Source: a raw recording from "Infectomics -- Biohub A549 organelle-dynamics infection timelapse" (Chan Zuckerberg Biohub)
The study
Live A549 human lung adenocarcinoma cells carrying a fluorescent organelle reporter are filmed on Mantis, a label-free and light-sheet microscope, to follow organelles with and without flavivirus infection. With this marker the record lists uninfected cells and dengue virus at MOI 5, 12 fields each.

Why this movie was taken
It is one of many fields in the collection and serves as an uninfected control, with no virus or vehicle added. Nobody chose it for what it shows, so it may be uneventful. Top panel: fluorescence, green = TOMM20 (mitochondria), magenta = mCherry viral infection sensor. From general knowledge, not the record, such sensors are anchored in the endoplasmic reticulum and move into the nucleus once a viral protease cuts them. Bottom panel: label-free phase of the same field, one plane. 0.178 µm per pixel; 33 frames, 28.3 min apart, from 3.5 to 18.58 h after the other wells were infected. Fluorescence is a projection that may not span the whole cell depth, shown with gamma 0.7 and fixed contrast; the brightest parts can saturate. Bleaching, drift and focus are not corrected. Other fields of this well may overlap and show the same cells.

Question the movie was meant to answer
Without virus, how do the mitochondria, the sensor signal and the cells' shape, position and number behave over about 15 h, as a baseline for infected wells?

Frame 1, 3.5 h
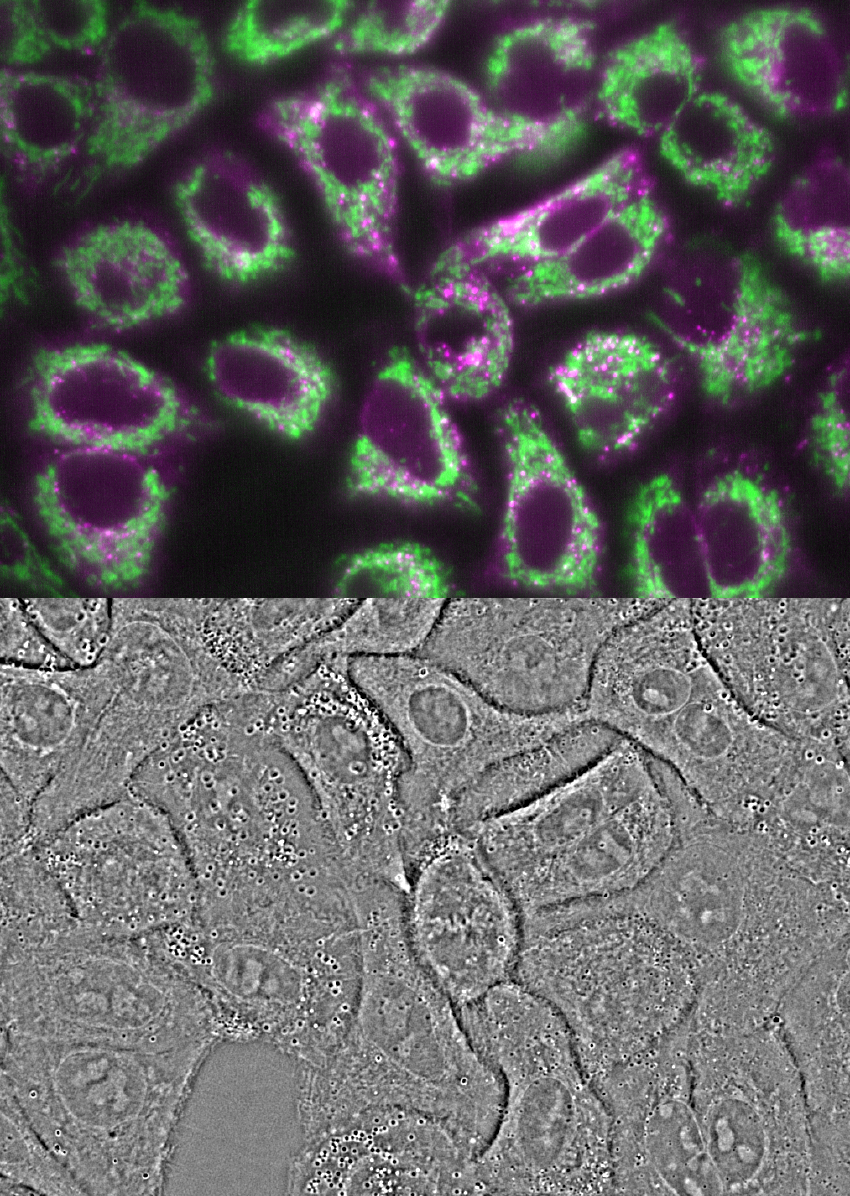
These A549 lung adenocarcinoma cells form an almost closed epithelial sheet, with one cell-free gap still open to spreading or migration. TOMM20, an outer-membrane import receptor, reports where mitochondria lie. In most cells they form a dense perinuclear network of short tubules and grains, often heavier on one side of the nucleus, with few reaching the thin margins that phase shows extending well beyond it. A sensor of this kind is held at the ER until a viral protease frees it to enter the nucleus (PMC9640912). No virus was added here, so the experiment asks how much mitochondria, sensor and cells change through ordinary growth.

The sensor already gives bright cytoplasmic puncta and a weak, even signal over nuclei. That faint nuclear level is therefore baseline rather than evidence of infection. The puncta may be sensor in lysosomes or aggregates; autofluorescence is unlikely, because uninfected cells of this set that appear to lack the sensor show none at the same contrast. Most cells are in interphase, spread flat with intact nuclei and clear nucleoli, and some hold many refractile granules, probably lipid droplets or other vesicles. The central cell is in mitosis: it has rounded, its chromosomes are gathered in a metaphase-like band, and its mitochondria and puncta sit around the area the chromosomes and spindle occupy. The sheet is healthy and proliferating.

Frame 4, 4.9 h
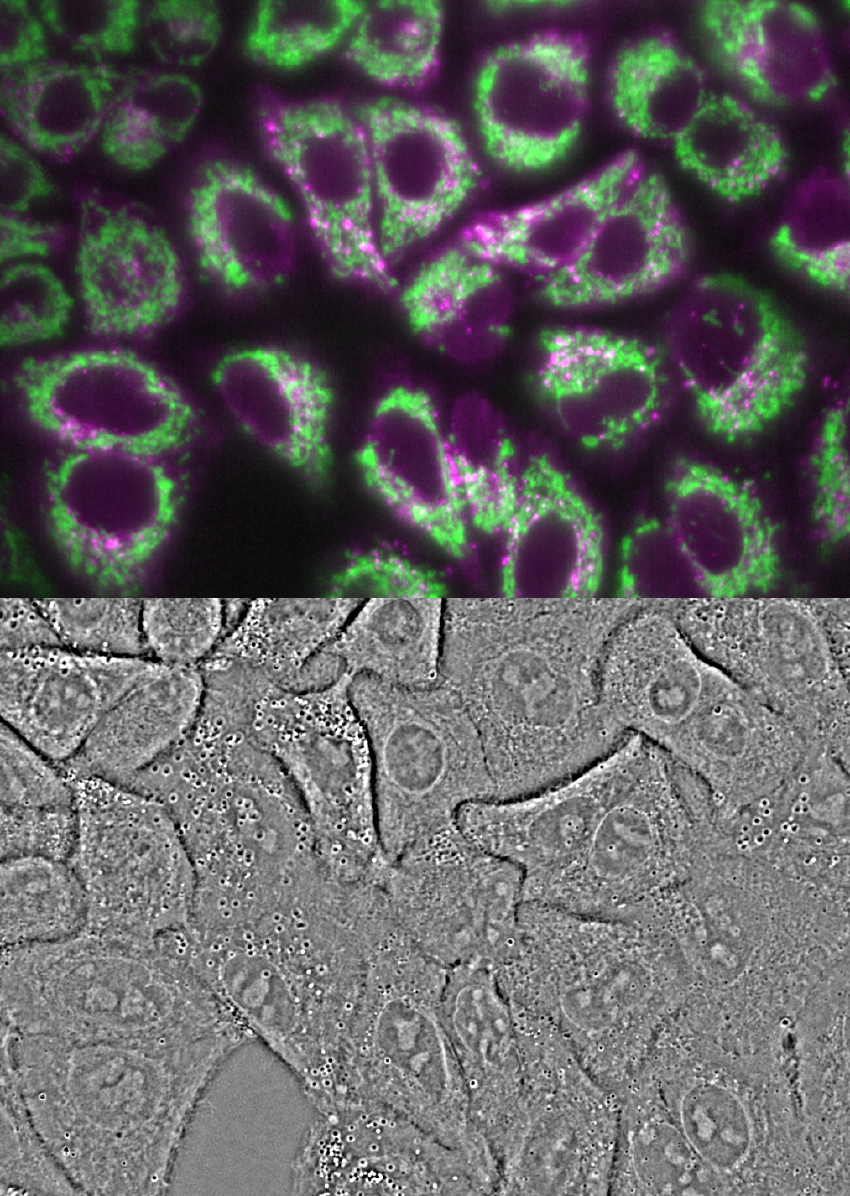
The sheet gains cells by two divisions. By 4.0 h the central metaphase-like band has given way to two small rounded daughters, and over the next hour they spread back into the sheet with nucleoli visible again. Toward the upper left, a large flat cell narrows at 4.0 h and has contracted and split by 4.4 h, its TOMM20 signal briefly dim; by 4.9 h one daughter has a nucleus again beside its sister at the field edge. In both pairs mitochondria gather on the side away from the sister while the new nuclei face each other. In other human cells mitochondria ride growing microtubule tips toward the daughters' outer edges at the end of mitosis (PMC4538849), which could give this mirror-image layout.

The sensor's puncta were shared out too. Its diffuse signal over the central upper daughter's nucleus is about one and a half times the typical nucleus, perhaps because soluble sensor was trapped as the envelope re-formed, or because the cell is still thick. Two undivided neighbours are about as bright, so expression alone could also explain it. Nuclear sensor soon after division therefore need not mean infection.

Near the left side, mitochondria creep over a flat cell's nuclear area, possibly an early step into mitosis. The cell-free gap stays open, and mitochondria elsewhere remain mainly perinuclear.

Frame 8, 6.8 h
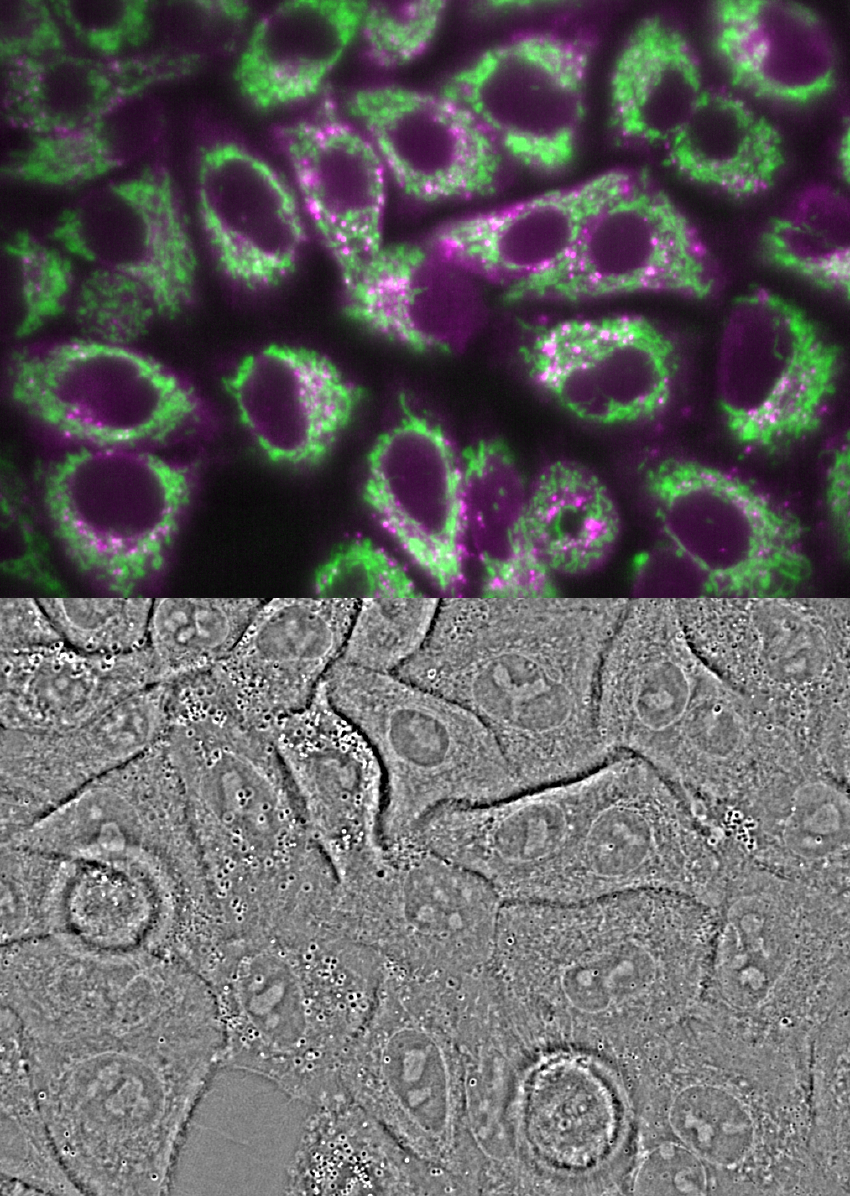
The sheet is still cycling: another cell, beside the lower daughter of the central division, has just entered mitosis. It was flat with an intact nucleus and a TOMM20 ring at 6.3 h, but by 6.8 h it has rounded, and short mitochondrial tubules fill the former nuclear area except for a small central hole. The envelope has probably broken down, with condensed chromosomes or the spindle excluding organelles from that hole.

Near the left side, the cell whose mitochondria had been creeping over its nuclear area rounded by 5.4 h, with TOMM20 now as dense at its centre as at its rim, and stays round at 6.8 h without visibly dividing, its TOMM20 signal dimmer as a neighbour moves alongside. Prolonged mitosis and loosening from the sheet are both possible.

The central upper daughter still has one-sided mitochondria and raised diffuse sensor over its nucleus almost 3 h after dividing, so neither feature is just a brief exit effect here. Neighbouring cells have spread slightly into the gap, which shrinks from about 440 to 370 µm² within the field.

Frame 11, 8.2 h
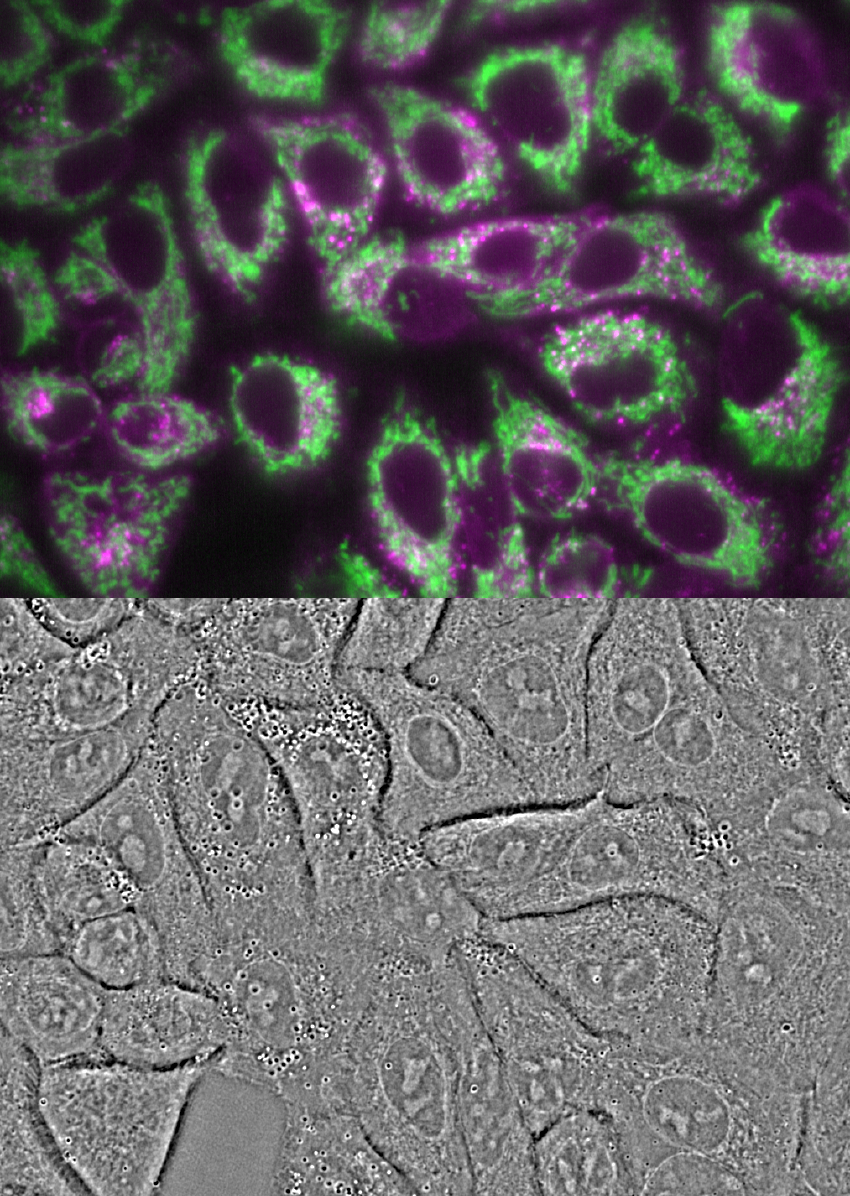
Proliferation has picked up: three cells divide in this interval and a fourth is entering mitosis. The cell beside the first division's lower daughter had split by 7.3 h. Its upper daughter has flattened by 8.2 h around a re-formed nucleus, with TOMM20-labelled mitochondria again concentrated away from its sister, as in the first division. Puncta that lay partly on the sister-facing side at 7.3 h are now mostly around the nucleus.

The long-rounded cell at the left also split by 7.3 h, so prolonged mitosis, not loosening, explains it. It stayed round for at least 1.4 h, perhaps because its spindle checkpoint was slow to be satisfied. The flat cell just below it went from intact nucleus to rounded cell to two daughters within about 57 min, so uninfected mitotic timing varies widely.

The cell beside the gap has now contracted; mitochondria and puncta fill its former nuclear area and its nucleoli are gone, consistent with nuclear-envelope breakdown.

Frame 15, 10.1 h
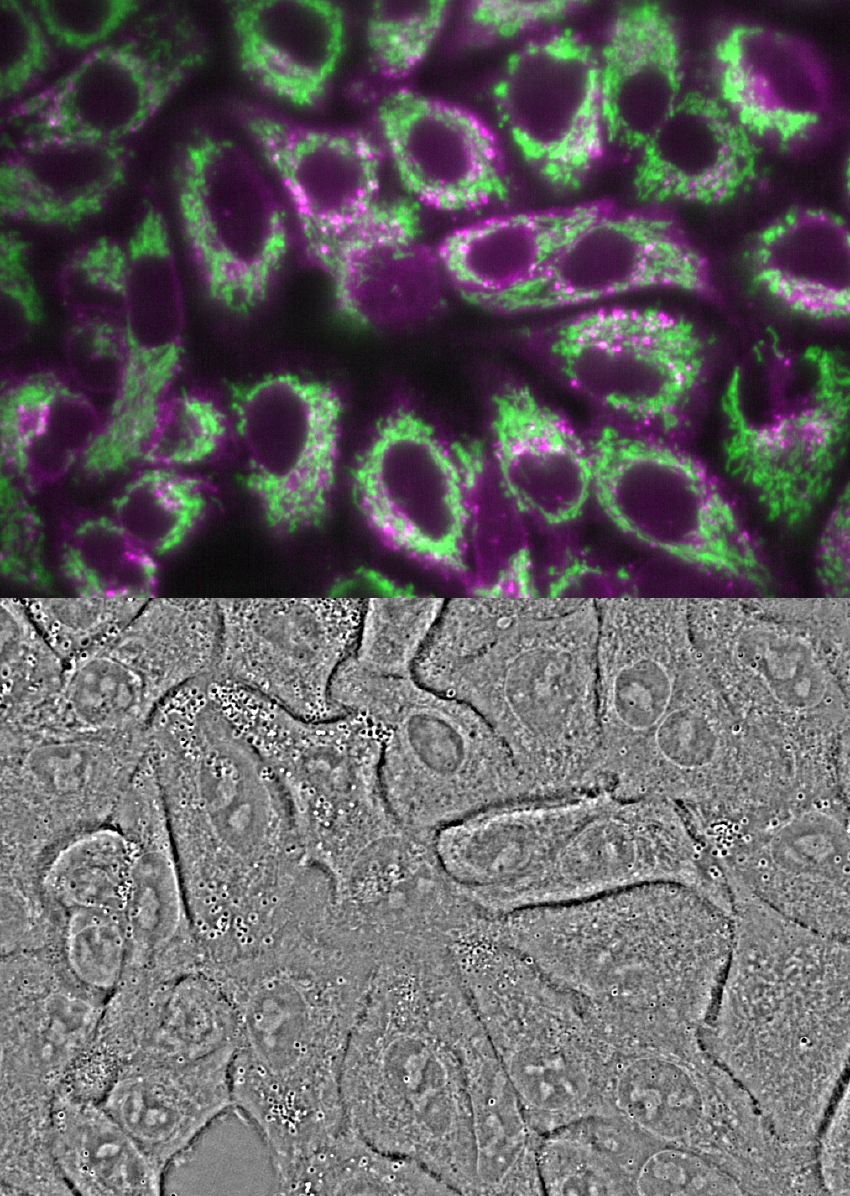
The sheet keeps proliferating. The cell beside the gap is pinching into two lobes at 8.7 h, with a blebbed margin and mitochondria and puncta in both halves. By 9.2 h there are two daughters, and by 10.1 h they have flattened around nuclei with nucleoli. The gap narrows but stays open.

The large cell at the right edge enters mitosis between 9.6 and 10.1 h: its nucleus and nucleoli vanish and TOMM20 tubules extend into the former nuclear area, pointing to envelope breakdown. It has not yet rounded.

At the left, an elongated cell pushes a mitochondria-filled process between two recent daughters. Its nucleus narrows and its mitochondria shift to both ends, probably because migration or crowding squeezes it and leaves little room beside the nucleus.

The first division's upper daughter still has raised diffuse sensor over its nucleus about 6 h after dividing, with nucleoli visible. That makes brief post-mitotic trapping less likely; cell thickness or expression may contribute.

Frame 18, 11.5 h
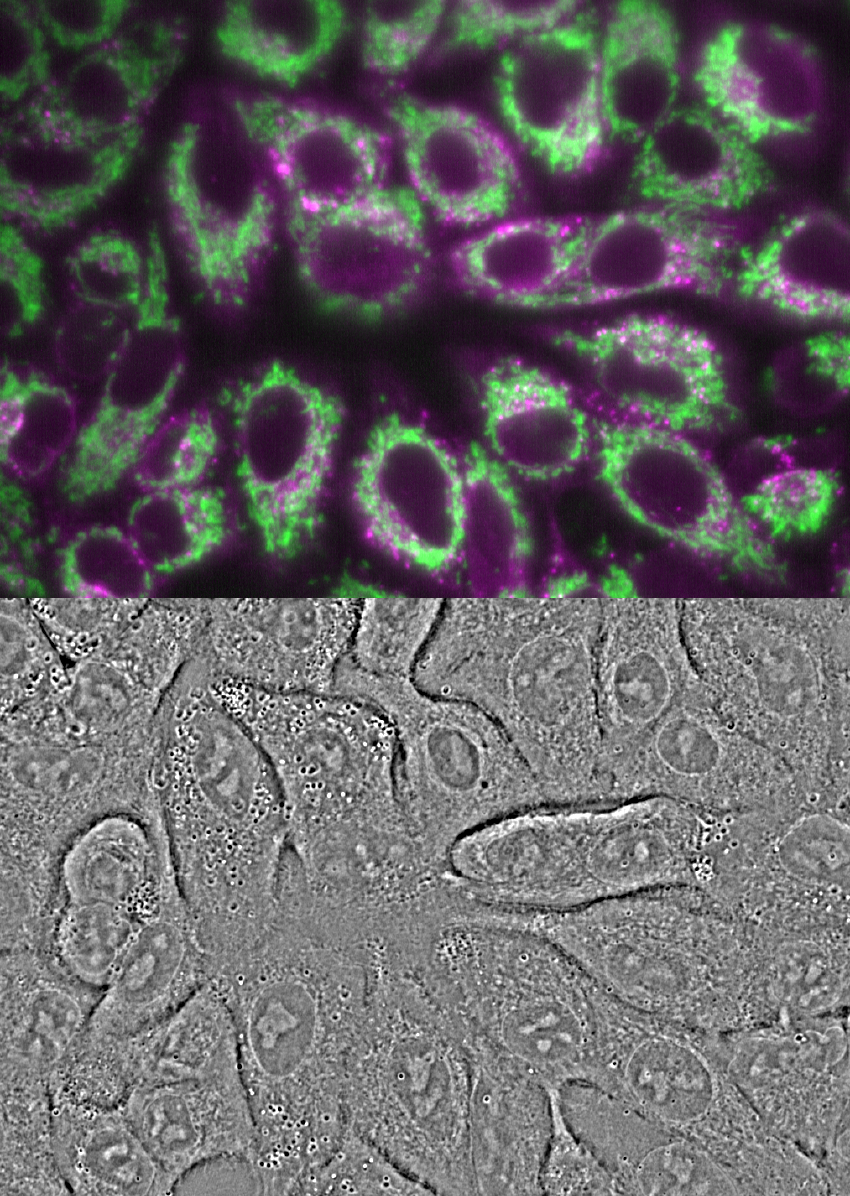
The sheet completes another division. The large right-edge cell was still flat at 10.1 h, yet by 10.6 h it is a blebbed, two-lobed cell with mitochondrial tubules and puncta in both halves. By 11.0 h its daughters are flattening around nuclei, with TOMM20 again densest away from the sister; by 11.5 h they have largely covered the space opened when the mother contracted.

At the left, the elongated cell's nucleus slips down past the compact daughters and broadens, while the mitochondria-filled process above it thins. Its narrowing was therefore reversible, supporting squeezing during movement.

The central cell that appears to be the first division's upper daughter now has mitochondria around its nucleus, though its diffuse sensor stays high. The two features are thus separable: organelles redistribute, while sensor level probably reflects expression or thickness.

The original gap keeps shrinking, to about 50 µm² within the field. Toward the lower right, a smooth patch widens beside a tapered process, but it keeps more phase texture and sensor signal than the true gap, so it is more likely a very thin lamella than bare substrate.

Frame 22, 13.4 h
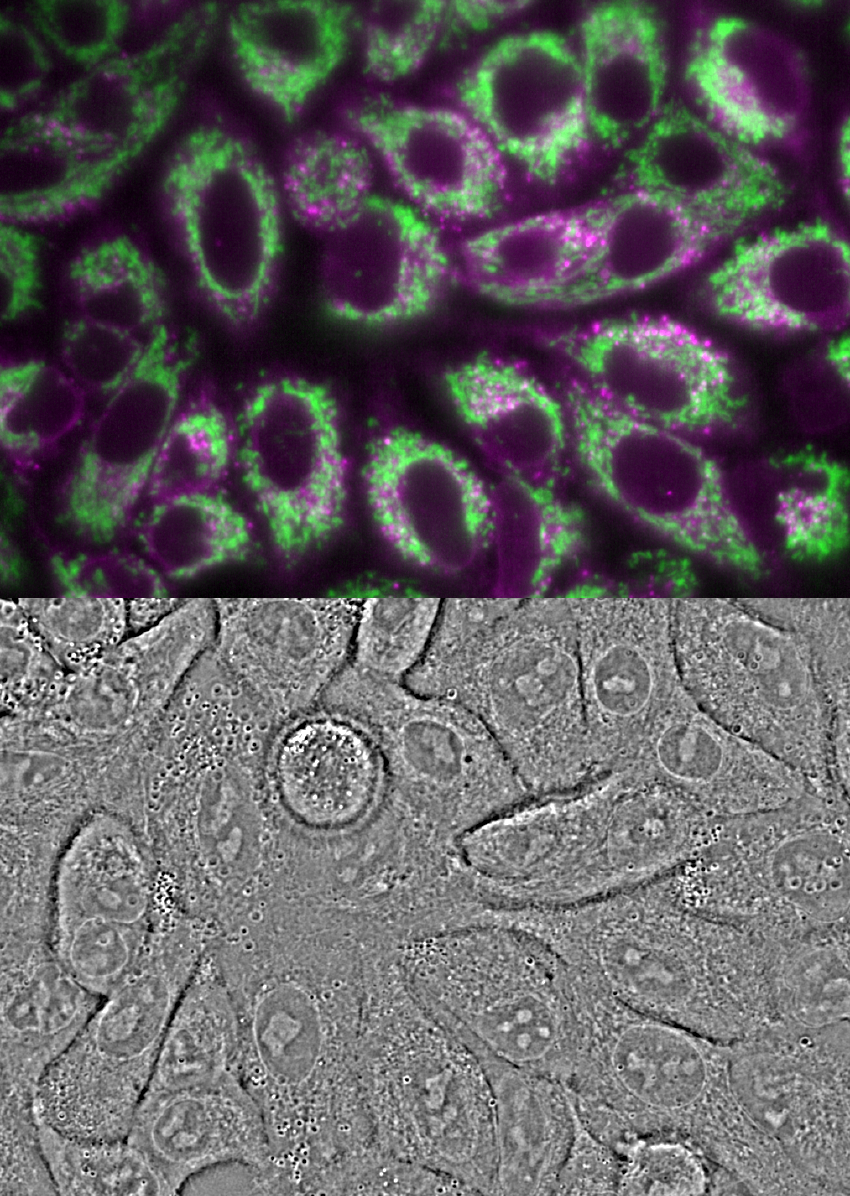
Another cell appears to be entering mitosis: the granule-rich cell above the centre. It keeps a clear nucleus through 12.5 h, contracts from its borders by 12.9 h as mitochondria encroach on the nuclear area, and is a sphere by 13.4 h. TOMM20 fragments and sensor puncta are now scattered throughout it, and its nucleus is no longer distinct, consistent with envelope breakdown. No chromosome plate is visible, so rounding before death remains possible, but earlier cells rounded similarly before dividing. Its dimmer TOMM20 may reflect mitochondria lifted out of the imaged depth rather than lost. A cell at the bottom edge has also contracted and rounded, with its fate still open.

The central cell below the sphere moves its mitochondria from around its nucleus to the side away from the rounding neighbour, while the granular cell to the left shifts from one-sided mitochondria to a ring. Mitochondrial asymmetry is therefore reversible in interphase, probably through microtubule transport or nuclear repositioning. The central cell's diffuse nuclear sensor meanwhile falls by about half, to near the level of a typical nucleus, so its earlier rise was not permanent; flattening or dilution could explain the loss. The smooth patch beside the tapered process has narrowed again.

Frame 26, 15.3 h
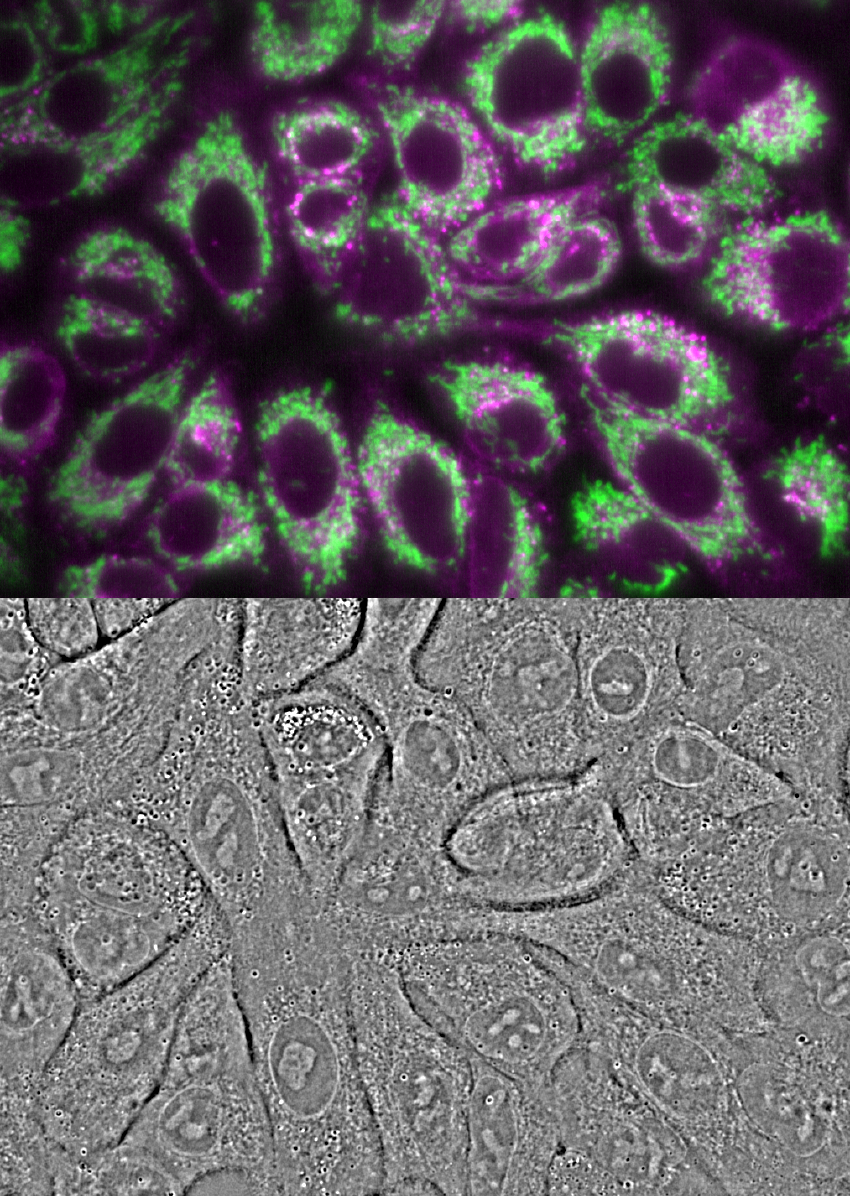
The sheet completes two more divisions, and probably a third at its edge. The granule-rich sphere has split by 13.9 h, so its rounding was mitotic rather than the start of death. The daughters are unequal: the upper is larger and keeps most of the refractile granules, which were apparently partitioned passively. By 15.3 h, TOMM20 and sensor puncta ring both nuclei, so mitochondria need not settle opposite the sister.

Between the centre and the right edge, two cells have shared one compact, thick-edged outline since the start. The right-hand cell of this compact pair still has a nucleus at 13.9 h, is two-lobed at 14.3 h, and has two daughters by 14.8 h. One nestles back against its old neighbour, while the other flattens beyond the pair's border. The nestled daughter's mitochondria become long, curved tubules by 15.3 h, consistent with fusion or stretching as it flattens.

The rounded bottom-edge cell re-spreads by 13.9 h around a new nucleus that faces the field edge, with mitochondria on the other side, as in a daughter whose sister lies out of view; division is therefore probable and death unlikely. At the upper right, an interphase cell's mitochondria swing from one flank to another, again showing mobile asymmetry.

